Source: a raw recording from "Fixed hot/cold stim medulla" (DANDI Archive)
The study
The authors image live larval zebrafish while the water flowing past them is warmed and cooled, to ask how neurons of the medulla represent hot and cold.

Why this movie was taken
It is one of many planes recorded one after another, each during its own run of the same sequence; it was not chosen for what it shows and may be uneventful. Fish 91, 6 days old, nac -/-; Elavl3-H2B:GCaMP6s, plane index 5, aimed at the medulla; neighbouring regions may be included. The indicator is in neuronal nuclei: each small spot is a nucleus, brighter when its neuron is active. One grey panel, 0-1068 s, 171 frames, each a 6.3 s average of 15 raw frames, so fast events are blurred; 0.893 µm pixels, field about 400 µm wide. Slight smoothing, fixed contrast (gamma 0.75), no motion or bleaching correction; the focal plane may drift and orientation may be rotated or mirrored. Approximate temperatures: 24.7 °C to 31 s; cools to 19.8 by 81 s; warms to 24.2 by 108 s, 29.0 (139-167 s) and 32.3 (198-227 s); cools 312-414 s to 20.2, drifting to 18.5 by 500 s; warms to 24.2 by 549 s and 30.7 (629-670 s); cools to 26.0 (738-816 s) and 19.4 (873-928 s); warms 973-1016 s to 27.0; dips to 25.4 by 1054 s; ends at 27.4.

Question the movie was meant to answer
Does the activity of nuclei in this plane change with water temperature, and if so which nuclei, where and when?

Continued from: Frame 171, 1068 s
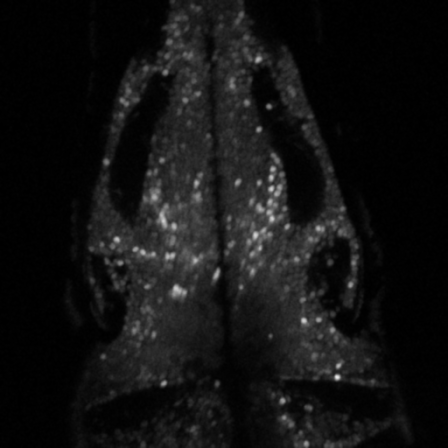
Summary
This medullary network probably receives temperature signals from skin-innervating trigeminal neurons, though the movie shows only calcium in nuclei. During each cooling, neurons on both sides switched on together: those rimming the lateral pockets, strings along the neuropil edges, caudal paramedian groups and scattered medial cells, with midbrain neurons joining. They were recruited at about 38-75 s, 358-415 s and 880-917 s. Activity peaked as fast cooling ended. In the long second cold it had sagged to roughly half its rise by 500 s; in the shorter third, most remained at 974 s. It dropped by 528 s and 986-993 s as warming began.

In warm water a sparser pattern remained, mainly an edge cluster and an opposite string. These were also visible near 24 °C and in the cold, so they may be mixed or tonically active. Two strong bilateral bursts (132 and 999 s) and a weaker one (641 s) came with nuclei stretched along the body axis, so they probably reflect swims or struggles. A one-sided burst at 1037 s came without visible stretching.

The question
Yes for cold, unproven for heat. The 295 s and 911 s frames have similar neuropil outlines, yet the pocket rims, caudal paramedian groups and many medial nuclei are far brighter in the cold, while the medial cerebellum is unchanged. Recruitment repeated in three coolings, and the last two shutdowns (503-528 s, 974-993 s) occurred with outlines largely held; the first (82-88 s) coincided with a depth shift. These cells are not exclusively cold-driven: caudal paramedian neurons were bright at 0 s, and the pocket rims at 666 s. Arousal may contribute, because midbrain cells brightened in all three coolings. The hindbrain columns were no brighter at 32 °C than at 24 °C, and the edge cluster dimmed at 691-710 s in steady hot water. Heat-specific neurons remain unproven, since movement, tonic firing and changing depth overlap.

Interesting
1. Shutdown while still cool. The cold population was nearly back to its earlier level within about 20-30 s of warming onset, at about 22 °C, the temperature at which the columns were half recruited on the way down. Rising temperature may withdraw cold drive or inhibit these cells. I am moderately sure. Test: warm from several cold baselines at different rates, with volumetric imaging, and silence inhibitory neurons.

2. A recurring temperature of recruitment, with adaptation. The medial columns and midbrain reached half their rise near 22 °C in all three coolings, which began from about 24.5 or 32 °C, so absolute temperature seems to matter more than time since cooling began. The fuller pocket's rim was less fixed (about 22-25 °C). Fading in continued cold suggests adaptation or a rate-sensitive component. Confidence is moderate with three trials at similar rates. Test: vary starting temperature and ramp rate independently, while recording trigeminal input.

3. Bursts without a common thermal trigger. The largest burst (132-138 s) arose in steady 24.4 °C water, before warming; the others came at 26.5 °C (641 s) and 23 °C (999 s) during warming. Hindbrain columns lit together within one 6 s step while cerebellum and midbrain stayed comparatively dim, and a compact group at the cerebellar border joined. Movement is fairly certain, a link to warming is not. Test: record tail movement or ventral-root activity, and repeat in paralysed fish.

